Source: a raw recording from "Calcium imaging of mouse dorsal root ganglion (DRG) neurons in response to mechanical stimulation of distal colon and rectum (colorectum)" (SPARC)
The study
Ganglia still connected to the colorectum are kept in warm Krebs solution while the colorectum is distended, sheared by fluid flow or exposed to chemicals. The aim is to characterise the mechanical and chemical sensitivity of colorectal afferents and map them across spinal levels.

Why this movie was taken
It is one of many routine recordings, here the T12 ganglion of an 18.5-week female, zymosan group. The stimulus, inferred from the file name, is probably graded distension (15 to 60 mmHg); onset times are not recorded. VGLUT2 sensory neurons express GCaMP6f (brighter when calcium rises); only a small share of a ganglion's neurons serve the colon. Widefield. Top: fluorescence, reduced in size. Bottom: same field, aligned, each spot's rise over its baseline relative to its surroundings (black none, white 4%), lightly smoothed; it hides field-wide changes, and movement, focus shifts or debris can light it up. Rings or crescents during shifts are probably dust. 175 frames, 0 to 34.8 s, about 0.2 s apart (one in 12 of 2100 kept, so brief events can be missed). The recorded frame rate and pixel size do not fit this file; scale unknown. No label identifies structures.

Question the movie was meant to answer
Does calcium change in any neurons of this ganglion during the recording, and if so where and when?

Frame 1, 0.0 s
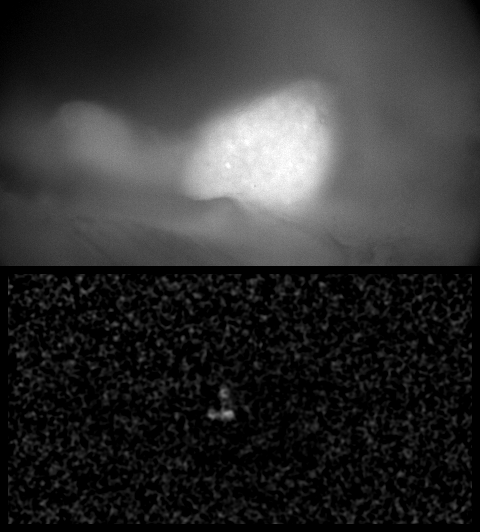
The bright body is the T12 dorsal root ganglion, a packed cluster of sensory cell bodies; the fainter strand and lobe beside it are probably nerve, root or neighbouring tissue. Each neuron has one axon that splits, one branch running to the periphery and the other to the spinal cord. When a colorectal ending is stretched, mechanically gated channels depolarise it, spikes travel to the ganglion, and those that invade the soma open voltage-gated calcium channels, so GCaMP6f brightens. Distension should therefore pick out the few colon-supplying neurons among many that serve other tissues. In other work, zymosan inflammation sensitises colorectal afferents, so responses at low pressures would be of interest here.

At the start most of the ganglion is quiet: its strong glow is resting GCaMP6f fluorescence summed over many VGLUT2 neurons at different depths, and most of it shows no local rise. The exception is a small group of about three spots in the part nearest the strand, already modestly above baseline. These may be a few neurons with raised calcium, from spontaneous firing or an earlier stimulus, but a small tissue shift could look similar. How they decay should help decide. The brightest soma nearby shows no clear rise, so its brightness probably reflects high expression or resting calcium rather than a current response.

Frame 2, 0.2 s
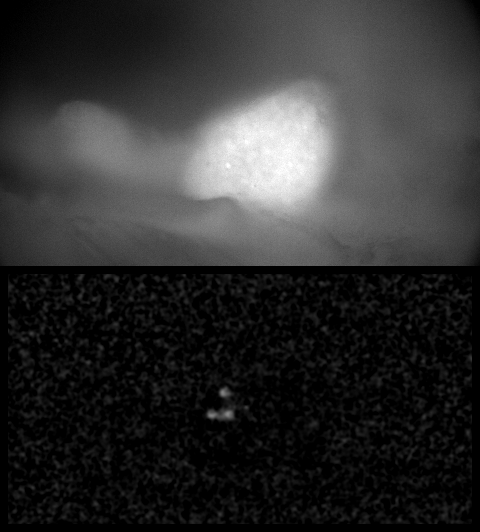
The same three spots stay above baseline, so this small group of probable neurons still holds raised calcium. One step of 0.2 s cannot show whether any of them is starting, holding or ending a response: the small changes between the two frames are within the grain. Each spot is now more compact and rounded, as expected of separate cell bodies, although the drop in background grain accounts for at least part of that sharpening. Neither the ganglion nor the neighbouring lobe moves measurably between the frames, so a fresh tissue shift did not make the signals, though an offset already present at the start would look the same.

In a similar mouse preparation GCaMP6f in ganglion somata returned to baseline 1 to 2 s after firing [PMC6513768], so continued spiking and slow clearance after an earlier burst would still look alike here. A faint speck beside the group is too close to the flicker to count as another active neuron. The rest of the ganglion shows no local response.

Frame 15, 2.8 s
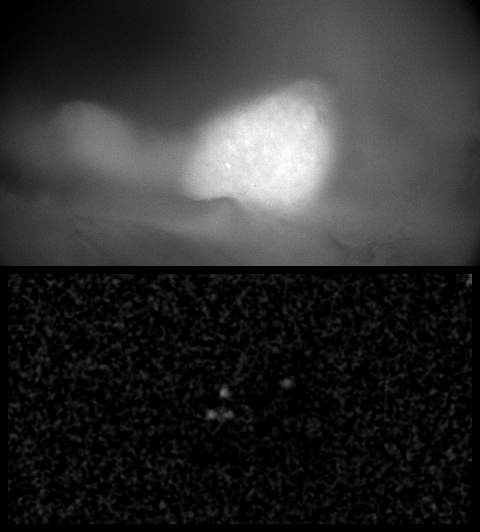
One neuron of the original group goes through a clear calcium transient. The paired spot nearer the strand climbs by more than half from its starting level to a peak at about 1.2 s, then falls smoothly to roughly 60% of that peak by 2.8 s. A rise over about a second and a slower decay is what a short train of spikes should give, as calcium entry stops and pumps and buffers take over. Its partner does the opposite, fading through the first 2 s with only a small rebound at the end, while the third cell holds level. Three time courses in unmoving tissue mean three separate cells rather than one shared shift.

Deeper in the ganglion, on the side away from the strand, two other soma-sized spots flash for under a second at about 1.4 s, one of them close to the upper margin. The other lights up again in exactly the same place from 2.6 s and is still rising at 2.8 s. Single action potentials in colorectal preparations give GCaMP6f rises of more than 3% that fade within 1 to 2 s [PMC6513768], so isolated spikes are a reasonable reading, and coming back to one spot is unlike drifting debris. With no recorded stimulus time they could be spontaneous or evoked.

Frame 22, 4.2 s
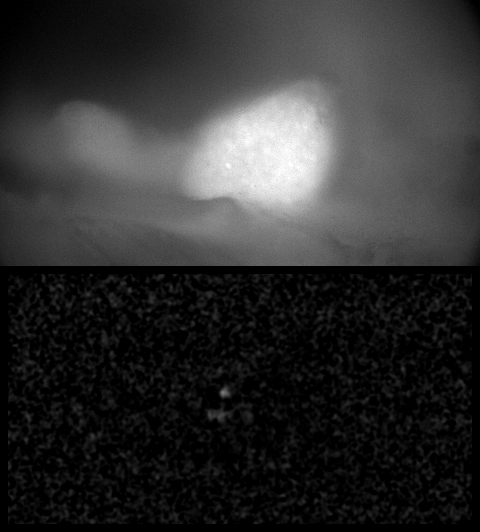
The probable neuron deeper in the ganglion ends its brief signal. It peaks at about 3.0 s, is falling by 3.4 s and is lost by 3.6 s, roughly a second from start to finish. The signal keeps to the same soma-sized spot as its weaker flash at 1.4 s, and neither ganglion nor lobe moves measurably at this time, so one or two isolated spikes, cleared quickly, now look more likely than movement or debris. The course is still short for a somatic transient, so the case is not closed.

Near the strand, the steady cell keeps its raised calcium, so it remains the best candidate for continued low-rate firing. The paired cells both dim, as expected while calcium is pumped out, and from 3.2 s their spots merge into one patch. Calcium loss in two cells would not fill the gap between them. A weak signal from a deeper cell lying between them could, as could a small focus change, and a faint arc beside the patch at 4.2 s leaves the second possible. No other neuron clearly responds.

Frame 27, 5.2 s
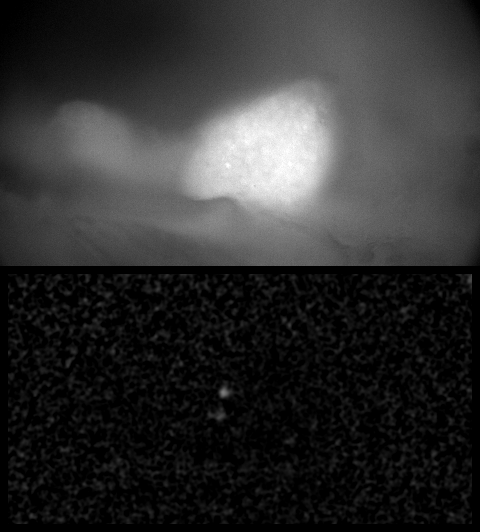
The steady cell near the strand still holds its raised calcium, with no clear rise or fall across this second. It has now stayed up for about 5 s. In a similar preparation GCaMP6f in ganglion somata returned to baseline 1 to 2 s after firing and summed when spikes came faster than one every 2 s [PMC6513768], so a flat plateau this long probably means the neuron is still firing at a low, regular rate. Slow clearance of a large load, as mitochondria release calcium they took up, is less likely to look so level.

The neighbouring pair goes on losing calcium. The cell farther from the strand falls close to background by 5.2 s and its partner is weak, leaving a single faint patch between and over them. The arc beside it has faded, which fits a small displacement better than a neuron's response. The spot seen deeper at 3 s has not returned, and a faint speck elsewhere in the ganglion is no stronger than flicker. No new neuron is recruited, so nothing here marks the start of a distension step.

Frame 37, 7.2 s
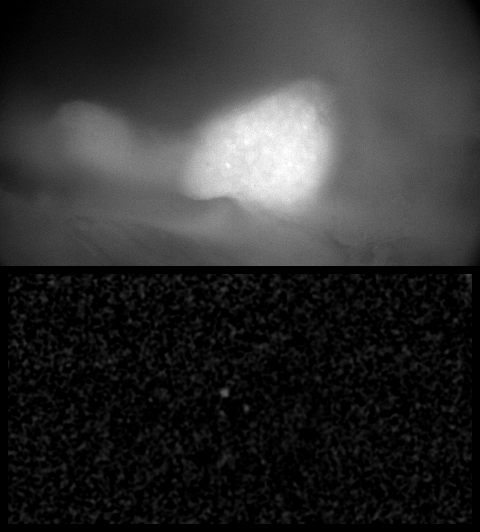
A weak local signal builds up a little deeper in the ganglion than the steady cell, emerging at about 6 s, clear by 6.6 s and still there at 7.2 s. It lies over one of the brighter somas, where a faint speck had already shown in the first second and a half, so it may be a neuron raising its calcium again with a few spikes. The tissue barely moves between 6 and 7 s, so a shift is not an obvious cause, but a small focus change could sharpen one cell. A real transient should now peak and fade smoothly.

The steady cell ends its plateau at about 5.6 s and has lost roughly a quarter of its signal by 7.2 s, consistent with firing that has slowed or stopped and calcium being pumped out. The neighbouring pair has reached background, completing its decay; what wavers between the two positions until about 7 s is a weak patch that may be displacement or an out-of-focus cell. Nothing resembles the recruitment of several neurons by distension.

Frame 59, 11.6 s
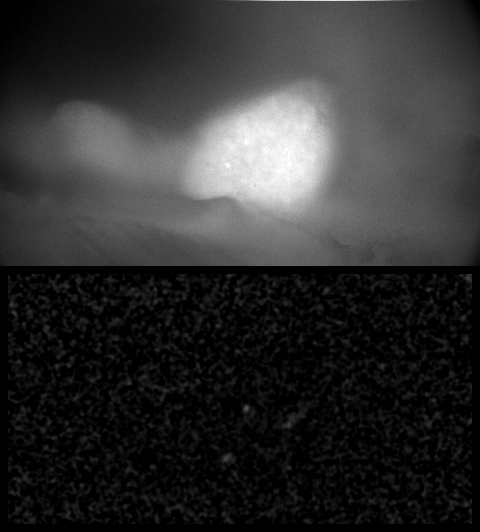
The longest-lasting signal has now ended: the steady cell near the strand fades smoothly from about 5.6 s, is down to a third of its plateau by 8.6 s and is lost in the background between 9.4 and 10.4 s. The fall is close to a single exponential with a time constant of nearly 3 s, and the tissue neither moves nor softens while it happens, so this is most simply calcium being pumped out after firing stopped or thinned out.

The weak signal deeper than that cell is still present about 5 s after it appeared. It dips at 8.6 s and returns by 9.4 s, without the smooth peak and decay I expected of one brief burst. Repeated low-rate firing is possible, but so is a soma moving in and out of focus.

A faint patch near the ganglion margin by the tissue fold persists and is clearest at 11.6 s; a sharp tissue edge like that lights up with very small shifts. A further patch, building from about 8 s and strongest near 10.6 s, becomes an elongated streak longer than a soma, more like displacement than one neuron. These weak, staggered changes do not suggest synchronous distension recruitment.

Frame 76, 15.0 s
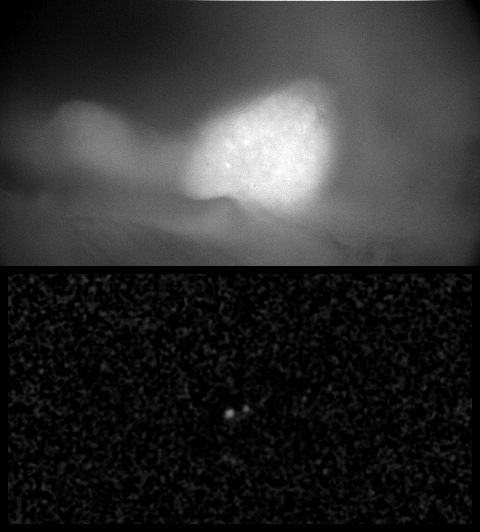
A neuron on the strand side of the weak, persistent cell is probably building up calcium. No signal stands out there at 13.2 s, but a compact spot is present at 13.8 s, stronger at 14.4 s and brightest in the field at 15.0 s. A climb lasting over a second suggests calcium summing across repeated spikes, faster than the cell can pump it out, rather than one brief burst. It lies in the region of the original group, so it may be one of those cells becoming active again.

The persistent cell dips slightly around 13.2 s, then recovers without a matching climb, which argues against a shared shift. Somas do look crisper by 15.0 s, so refocusing could contribute, although the very bright soma nearby shows no comparable rise.

The elongated streak has vanished, and the patch by the fold fades and only faintly returns, supporting displacement for the streak. One clear riser could be a distension response or spontaneous firing.

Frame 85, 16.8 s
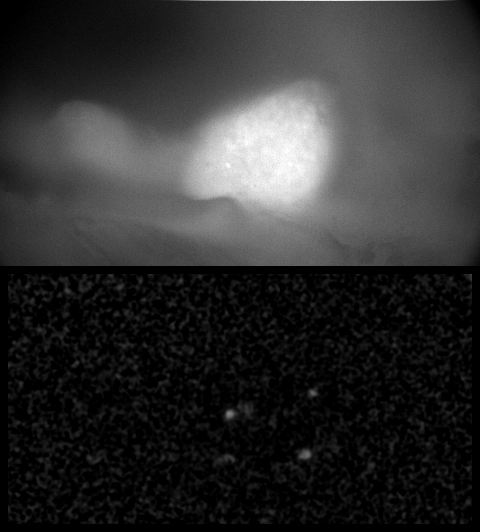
Two probable neurons on the side of the ganglion away from the strand start to raise their calcium almost together. The one nearer the far margin emerges weakly at 16.2 s and strengthens by 16.8 s. The other, nearer the base, is barely hinted at by 16.4 s, then stands out at 16.8 s. Near-simultaneous onset in separate cells is what a shared input such as a distension step could produce, and is the closest thing to recruitment so far, but coincident spontaneous firing is possible.

The climbing neuron near the strand has levelled off and holds to 16.8 s, perhaps because calcium entry from continued spiking now roughly matches removal. Its persistent neighbour weakens and smears into a diffuse patch, unlike a calcium fall within one soma. With arcs also appearing by the fold and outside the ganglion, this suggests some displacement or defocus at 16.8 s, which could exaggerate the new spots. Their persistence and decay will be the test.

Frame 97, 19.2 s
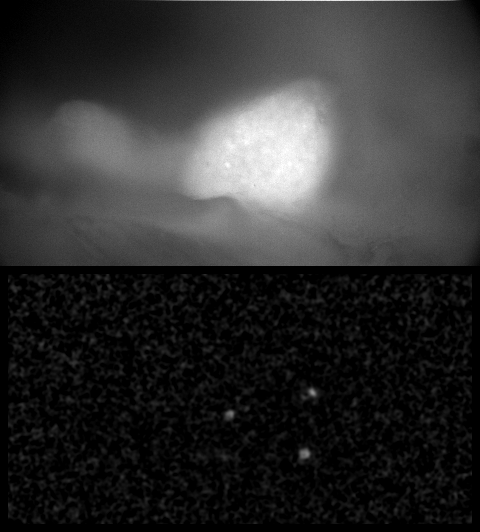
The two probable neurons on the side away from the strand are holding raised calcium, so they pass the first part of the persistence test. Both spots stay in place through 19.2 s and remain soma-sized. The one nearer the far margin strengthens somewhat, and the basal one becomes rounder with little change in peak. Meanwhile the arcs by the fold and outside the ganglion fade, so displacement at 16.8 s is now a weaker explanation for these two. More than 2 s without decay suggests continued spiking rather than one brief burst, as a slowly adapting stretch afferent would give during held distension, though ongoing spontaneous firing would look similar.

The neuron near the strand stays active but is slightly dimmer by 19.2 s, perhaps as its firing slows and calcium removal gains ground. Its diffuse neighbour fades into the background, through falling calcium, refocusing or both. No further cell clearly joins, so any shared input is reaching very few neurons here.

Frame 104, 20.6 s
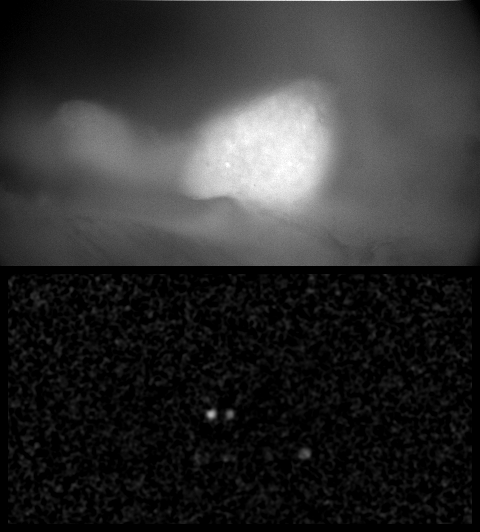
A neuron that was active at the start of the recording fires again, strongly. Its soma-sized spot, right beside the active cell on the side toward the strand, first shows at about 19.2 to 19.4 s, matches its neighbour by 19.8 s and is the brightest in the field by 20.6 s. It lies where the strandward cell of the opening pair peaked at 1.2 s, and the neighbour lies on the other member of that pair, so both cells are in a second bout, this time starting about 6 s apart. A rise spread over more than a second suggests repeated spikes adding calcium faster than it is cleared. The neighbour dims slightly meanwhile and the tissue holds still, so a shift brightening this whole area is unlikely.

The two cells that rose together away from the strand now separate. The one near the far margin fades from 19.6 s and is essentially lost by 20.4 s, as if its firing stopped and calcium was pumped out; the basal one dims only modestly. Different adaptation to one held distension could explain this, but so could independent firing, so their paired onset is weaker evidence of a shared stimulus. A small spot between them flashes near 19.6 s, too weakly to call an active cell.

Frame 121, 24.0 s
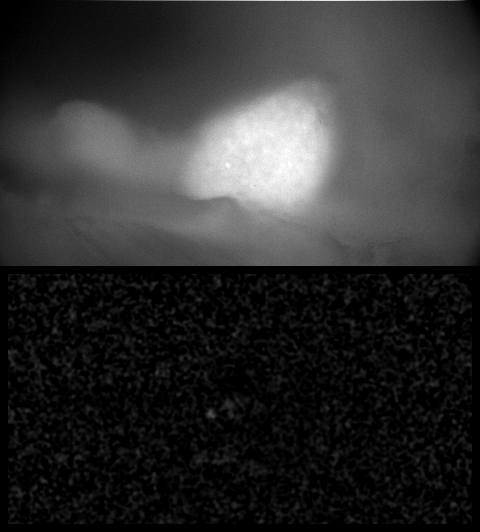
The reactivated neuron near the strand has given the clearest calcium transient so far. It peaks at about 21.0 s, stays near that level to 21.6 s, then fades steadily in the same soma-sized spot to under 40% of peak at 24.0 s. A rise followed by a slower, smooth decay is what a train of spikes should give: entry through voltage-gated channels outpaces clearance, then firing slows or stops and pumps and buffers bring calcium down. The decay constant, about 2.4 s, matches the one this cell showed after its first bout, as expected of one soma clearing calcium the same way twice.

Its neighbour also dims, and is barely visible by 22.8 s. From 23.6 s a diffuse patch forms just deeper than that neighbour and is growing at 24.0 s. The tissue does step slightly at 23.0 s, so displacement is possible, but a further cell beginning to raise its calcium would look like this too. The basal cell fades to background between 22.4 and 23 s. A soma-sized spot beside it lasts about a second around 21.6 s, much like the isolated flashes of the first seconds, and could be a single spike.

All three cells decline within a few seconds despite staggered onsets. An easing distension could do this, as could independent bursts ending.

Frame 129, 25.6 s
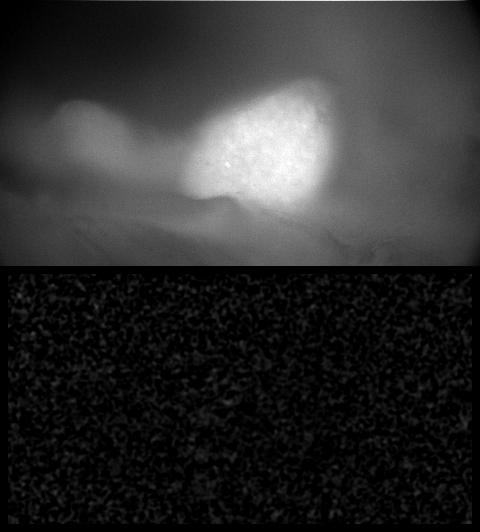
As one neuron near the strand finishes its bout, another close beside it is raising its calcium. The first cell's spot is still compact at 24.2 s, weaker by 24.6 s and lost soon after 25.0 s, completing a transient of roughly 5 s. Firing has probably stopped or become too sparse to outpace the pumps and buffers that clear calcium, and a small jump of the tissue at 24.6 s may have hastened the spot's disappearance slightly.

The second signal, a little deeper and between the sites of the earlier cells, climbs from 23.6 to 24.4 s and then does not go away. Its outline is elongated at 24.6 s and streak-like at 25.6 s, but its level stays at about three-quarters of that first peak. The climb begins before the tissue jump, so displacement distorts the shape more than it explains the signal; low-rate firing in one soma is the better reading. It lies about midway between the opening steady cell and one of the pair, so it is probably a different neuron from both.

Elsewhere the ganglion is quiet, with no sign of several cells being recruited together. Withdrawal of a distension, adaptation to one still held, or the end of spontaneous bursts could all leave it this way.

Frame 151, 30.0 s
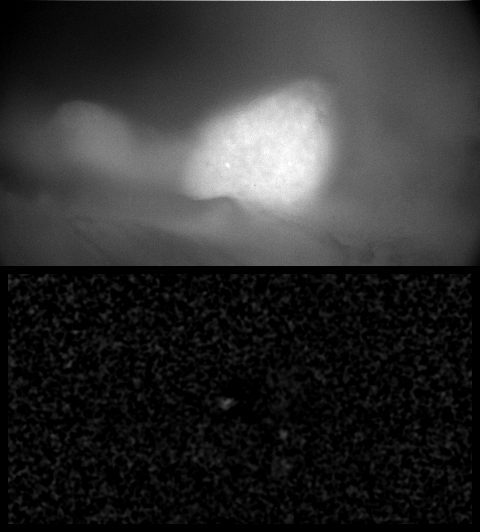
The neuron in the strand-side half of the ganglion that began to rise at 23.6 s is still raising its calcium. The faint streak of 25.6 s firms into a compact spot by 26.4 s, strengthens unevenly to about 28.4 to 29.4 s, dips at 29.8 s and is partly recovered by 30.0 s. Holding and slowly gaining at one place for more than 6 s fits repeated low-rate spiking in one soma, with each spike adding calcium before the last has been cleared. The dip and the stretched outline come as the tissue jumps and softens slightly at 29.4 to 29.8 s, so that part is probably displacement. A dark area beside the spot lies over the bright soma that carried the weak signal earlier: its fluorescence has sunk below its own baseline, through lower calcium, a focus change or both.

Two weaker signals join on the side away from the strand. A small spot builds from about 28.4 s, peaks at 29.6 s and is fading by 30.0 s, in the place of the weak flash near 19.6 s, so it may be one cell firing occasionally. A fainter patch nearer the base flickers from about 26 s and is diffuse by 30.0 s; it lies beside the earlier basal cell rather than on it, close to the ganglion edge, where small shifts matter most. Loosely grouped activity could follow a new distension step, but the staggered onsets also fit independent firing.

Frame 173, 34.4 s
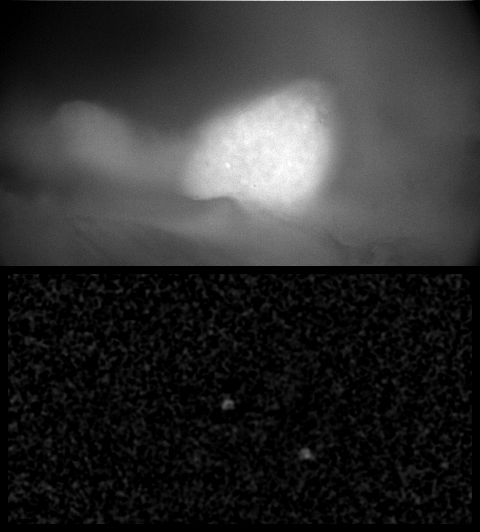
Two probable neurons are now holding raised calcium: the strand-side cell and the basal cell on the opposite side. The first regains a compact soma shape by 30.8 s and stays up to 34.4 s, strongest around 33.0 to 33.6 s. It has been raised since 23.6 s, nearly 11 s in one place, which favours repeated spiking over a single burst.

The basal cell starts to rise at about 30.4 s, is clear by 31.2 s, dips near 32.8 s and then strengthens to 34.4 s. Its spot falls exactly where the basal cell was active from 16.4 to about 22 s, so the same neuron is firing in a second bout. The far-margin cell that came on with it at 16 s shows only a weak signal at its own site from about 31.0 to 32.2 s. The same two cells starting close together twice would suggest a shared input such as a distension step, but the second far-margin signal is near the flicker, so this is tentative.

The two weak signals of 30.0 s are gone by about 31.6 s. Two cells with different onsets fit slowly adapting afferents during held distension, but equally ongoing spontaneous firing; most of the ganglion shows no local response.

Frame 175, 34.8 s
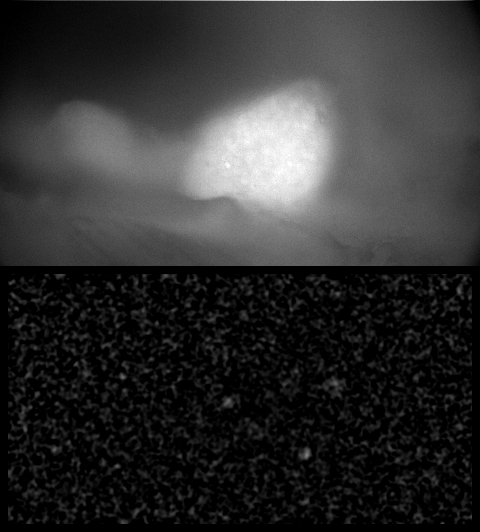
The basal cell is still holding, and slightly gaining, raised calcium as the recording ends. Its compact spot stays in place through 34.8 s, extending this second bout to about 4 s and favouring continued spiking. The strand-side cell also remains raised: its outline changes in the last frame, but its level at the centre does not fall. The grain that roughens the whole field at 34.8 s matches that of the very first frame and comes from smoothing running out at the ends of the recording, not from the tissue.

A diffuse patch appears at the far edge of the ganglion at 34.6 s and strengthens by 34.8 s. The ganglion does not move measurably then, so displacement is not demonstrated, but the patch lies on the tissue boundary without a soma outline and is too brief to count as a newly recruited neuron.

Over the whole recording, calcium probably changes in about six neurons, most convincingly the strand-side cell that rose and decayed both at 0 to 6 s and from 19.4 to 25 s. Staggered onsets and the lack of stimulus times leave distension responses and spontaneous firing unresolved.

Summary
Distension or shear opens mechanically gated channels in colorectal endings. Spikes reaching the ganglion open voltage-gated calcium channels in the soma, GCaMP6f brightens, and pumps and buffers then restore baseline. Here most of the T12 ganglion shows no local rise.

Three probable neurons near the strand start with raised calcium. One of a neighbouring pair peaks at 1.2 s and both are near baseline by about 6 s; the third holds a plateau to 5.6 s and fades by about 10 s. The pair then fires again: one cell climbs from 13.4 s and holds to about 19 s, the other rises at 19.4 s, peaks at 21.0 s and is gone soon after 25.0 s, giving the clearest transient. Two cells on the opposite side come on together at 16.2 to 16.4 s; the far-margin one is lost by 20.4 s and the basal one by about 23 s. A further strand-side cell is raised from 23.6 s to the end, and the basal cell fires again from about 30.4 s to the end.

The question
Yes, with limits. Calcium probably changes in six neurons, four in the strand-side part of the ganglion and two on the opposite side, with rises of about 2.5 to 4.5% over their surroundings. Tissue shifts are a fraction of a display pixel and, when imitated, change these somas by less than 0.3%, so displacement does not explain them. Four somas show briefer flashes of about a second (1.4 and 3.0 s, 19.6 and 29.6 s, 21.6 s), which could be isolated spikes: single action potentials gave rises above 3% lasting 1 to 2 s in a similar preparation [PMC6513768]. The weak signal over a bright soma, the patches by the fold, the streak near 11 s and the edge patch at 34.8 s stay uncertain. Colonic splanchnic afferents do have somata at T10 to L1 [PMC6288476], but field-wide changes are hidden, times rest on frame number, and no stimulus times are known, so neither distension responses nor colonic supply can be assigned.

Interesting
First, the same neurons fire in repeated bouts. One of the pair peaks at 1.2 and again at 21.0 s and decays both times with a constant of about 2.4 s; its neighbour and the basal cell also return to the same spots. The basal and far-margin cells start together at 16 s and perhaps, weakly, at 31 s. The basal and far-margin sites are also active in a second distension recording of this ganglion, and the far-margin site during a shear recording, so these are real cells but not shown to be distension-specific. Fairly sure of the repeats, not of their cause. Full-rate traces aligned to pressure, with unstimulated recordings, would separate spontaneous bouts from successive steps.

Second, several active cells are close neighbours firing at staggered times. They might share a target, or be coupled through satellite glia, whose gap-junction coupling increases in mouse colonic inflammation [PMC4602093]. Low confidence; neighbours may be coincidence. Retrograde colonic tracing and gap-junction block, compared with uninflamed ganglia, would test these ideas.

Third, the brightest soma never clearly responds. It may express much GCaMP6f, hold high resting calcium, be damaged or serve another tissue. Moderately sure of its silence, not its cause. Nerve stimulation, high potassium and ratiometric calcium imaging would help.

